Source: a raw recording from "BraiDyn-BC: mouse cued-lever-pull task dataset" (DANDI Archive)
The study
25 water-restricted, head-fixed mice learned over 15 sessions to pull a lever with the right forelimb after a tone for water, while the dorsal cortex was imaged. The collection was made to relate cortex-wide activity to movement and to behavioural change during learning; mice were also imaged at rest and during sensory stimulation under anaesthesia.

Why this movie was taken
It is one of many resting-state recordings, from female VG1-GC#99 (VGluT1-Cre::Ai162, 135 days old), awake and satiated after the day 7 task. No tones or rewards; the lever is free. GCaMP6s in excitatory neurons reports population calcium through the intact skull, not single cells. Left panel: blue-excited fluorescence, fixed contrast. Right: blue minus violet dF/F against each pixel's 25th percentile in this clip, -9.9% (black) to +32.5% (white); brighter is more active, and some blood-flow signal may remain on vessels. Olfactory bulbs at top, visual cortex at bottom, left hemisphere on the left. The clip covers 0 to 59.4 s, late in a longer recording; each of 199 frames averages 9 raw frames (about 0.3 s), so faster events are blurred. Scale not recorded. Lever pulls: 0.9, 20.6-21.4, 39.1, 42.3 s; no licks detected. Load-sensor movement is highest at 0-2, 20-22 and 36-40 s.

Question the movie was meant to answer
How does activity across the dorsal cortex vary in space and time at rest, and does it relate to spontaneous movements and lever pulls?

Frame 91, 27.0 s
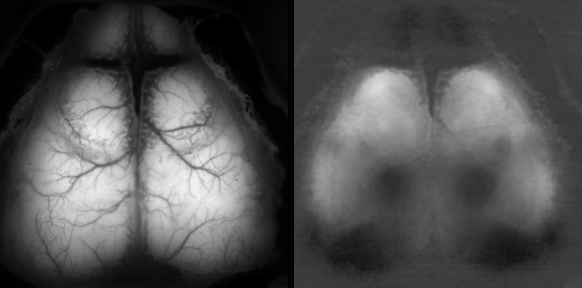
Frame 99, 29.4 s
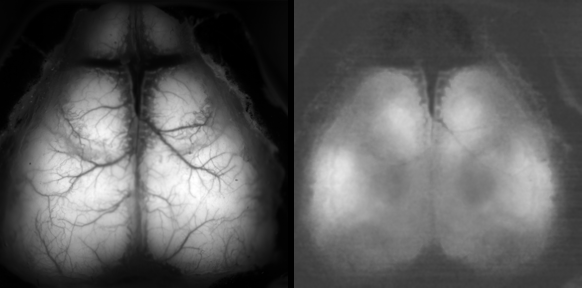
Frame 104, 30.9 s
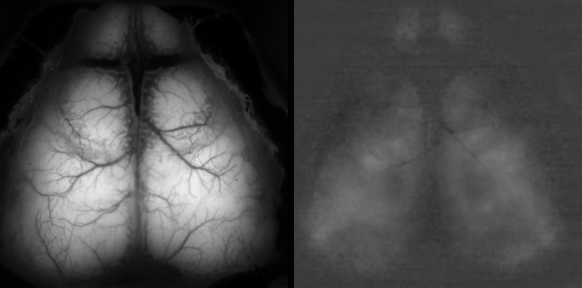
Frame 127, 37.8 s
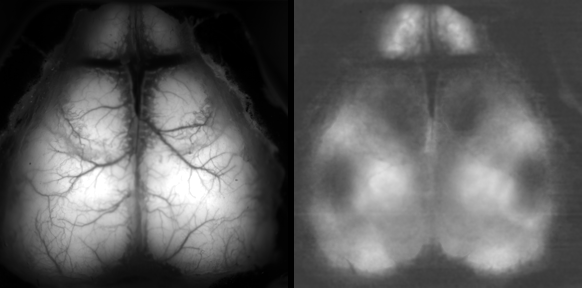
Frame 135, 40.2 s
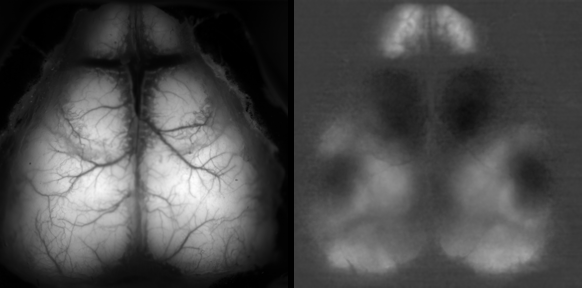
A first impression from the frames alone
A probable whisker network is among the most active areas in quiet and the weakest during strong movement. Seen: the medial frontal-lateral pair is bright at 29.4, 49.2 and 59.4 s with no pull, yet similar sites are the weakest islands at 37.8-39.0 s and already low at 1.5-1.8 s. Load-sensor movement does not track their activity, although it tracks parietal and posterior cortex. Established: superficial whisker motor neurons can hyperpolarise at whisking onset in other head-fixed mice. Inference: the network may run internally in quiet and be gated off by body movement, rather than the bright pairing reporting whisking.

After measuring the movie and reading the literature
Likely whisker areas barely follow body movement
In one resting mouse, two paired cortical areas that are probably whisker sensory and whisker motor cortex brighten together mostly while it sits still, and they look dark in three movement bouts mainly because the cortex around them brightens much more.

Two things could not be tested: whether the mouse was whisking, because no face video was supplied, and whether the areas are truly whisker cortex, because no sensory map was opened. Both names below are inferences from position and shape.

A mouse at rest does not have a quiet cortex. Here a lateral and a medial-frontal area in each hemisphere brighten together, at 0.92 correlation. Both exceed 8% in 12 events, 10 of them in low-movement bins. Uncorrected blue light shows the largest peak too. The dark islands at 39.0 s are the same places (overlap 0.75-0.88); the frontal match at 1.8 s is poor (0.30-0.37).

In movement the pair drops in rank, lateral from 76 to 16 and medial-frontal from 72 to 6, while parietal cortex goes from 40 to 96. The pair's correlation with load is near zero, and stays so when any one bout is removed; parietal cortex keeps 0.74-0.82. High rank in quiet is moderate, since peak amplitude ranks only 47-68.

'Gated off' is not established. Lateral cortex stays about at its quiet level in 3 of 3 bouts. Medial-frontal cortex is below quiet in 2 of 3, so a real fall there is possible. The pair fell into one bout and rose into another. Parietal cortex averages 18-21% in all three, which explains most of the contrast. A dip follows 3 of 3 bouts, but the deepest raw dip comes with no movement, and subtraction supplies about half of dip depth.

In five other movies, from this mouse and three others, the pairing holds in 5 of 5 and coupling to load is weaker than parietal in 5 of 5. Yet both areas rise with load in 5 of 5. Counting this clip, rank falls in movement in 6 of 6 for medial-frontal and 5 of 6 for lateral. Other mice were not registered. The rule is weaker coupling, not absence.

The best explanation, about 70%, is a whisker-related network loosely tied to body movement. Its cause is untested. Averaging, percentile baseline and the display floor affect speed, zero and dip depth, not location; a 59 s excerpt with three bouts limits any rule.

The nearest paper opened (PMC5883328) finds barrel cortex hyperpolarised and limb cortex depolarised by running. Inhibited superficial whisker motor cells (PMC5196025), strong resting fluctuations (PMC10592480) and the barrel-motor map (PMC5328594) are also known. What is left is a shared weak coupling of the two areas. The source passages read do not report it.

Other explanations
1. Active gating by body movement (about 20%). For: medial-frontal below quiet in 2 of 3 bouts, pair falls into bout 2; negative next-bin correlation; published hyperpolarisation. Against: lateral not clearly below quiet in 3 of 3; pair rises into bout 3; both areas rise with load in 5 of 5 other movies. Opposing layers could cancel in this signal (inference).
2. Bright events report whisking or facial movement (about 35% for at least some; can coexist with the best explanation; not testable). Network versus bulb r=-0.06, quiet -0.10, but the bulb is not a whisking measure.
3. Blood-flow residue (under 10% for the pattern). Implied violet runs opposite to the corrected signal (r about -0.6) and supplies about half of dip depth. Against: raw blue has the peak, the dips and no load correlation (0.04, -0.12).
4. Bright and dark sites are different areas (under 5% laterally; open for medial-frontal at 1.8 s).
5. Processing or excerpting. Subtraction, 25th-percentile baseline and display floor change dip depth and the zero level, but not the shared location. Averaging 9 frames hides fast events. The clip is 1,790 of 18,000 raw frames, so three bouts may not be typical.

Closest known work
PMC5883328 (opened): nearest. Widefield voltage imaging; running goes with hyperpolarised barrel cortex, depolarised limb cortex and transient V1 depolarisation. Same: barrel region departs from limb and visual cortex in movement. Differs: running and voltage; barrel falls there, while here it is near its quiet level; no medial-frontal region in the passages read. Left as new: only that the probable medial-frontal partner shares the weak coupling, in this mouse most clearly.
PMC5196025 (opened): whisker motor L2/3 hyperpolarises at whisking onset, L5 increases. Same area probably; cellular and whisker-aligned.
PMC10592480 (opened): frontal and other fluctuations strong at rest, smaller in locomotion. More lateral frontal region; variance and correlation measures.
PMC5328594 (opened): a barrel neuron's spikes map onto bilateral barrel and motor cortex. Same spatial pair; anaesthetised example, no movement contrast.
PMC6565743 (abstract only): barrel L2/3 and L5 increase in running with whisking, so print is not unanimous.
PMC11136495 (opened): neuron groups active with 'walk and whisk' or 'whisk'.
PMC10860602 (opened): only methods and first results passages seen; wM1 input changes barrel state.

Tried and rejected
My own earlier statement that the pair does not fall below its resting level in movement was narrowed: it used quiet bins that included post-movement dips; with those removed, medial-frontal is below quiet in 2 of 3 bouts. A movement-specific dip: weakened, see dip counts. Load correlation driven by one bout: rejected by leave-one-bout-out. Different bright and dark areas: rejected laterally. Blood flow for the whole pattern: rejected by raw blue. Violet regression: fitted slopes -0.43 to -1.52 in this clip, so implied violet is not a clean blood signal and regressed traces are not relied on. Near-zero load correlation as a rule: 0 of 5 other movies. Duplicate frames and saturation: none in the checks made. Ten searches, several off-topic, so absence from print is weakly tested.

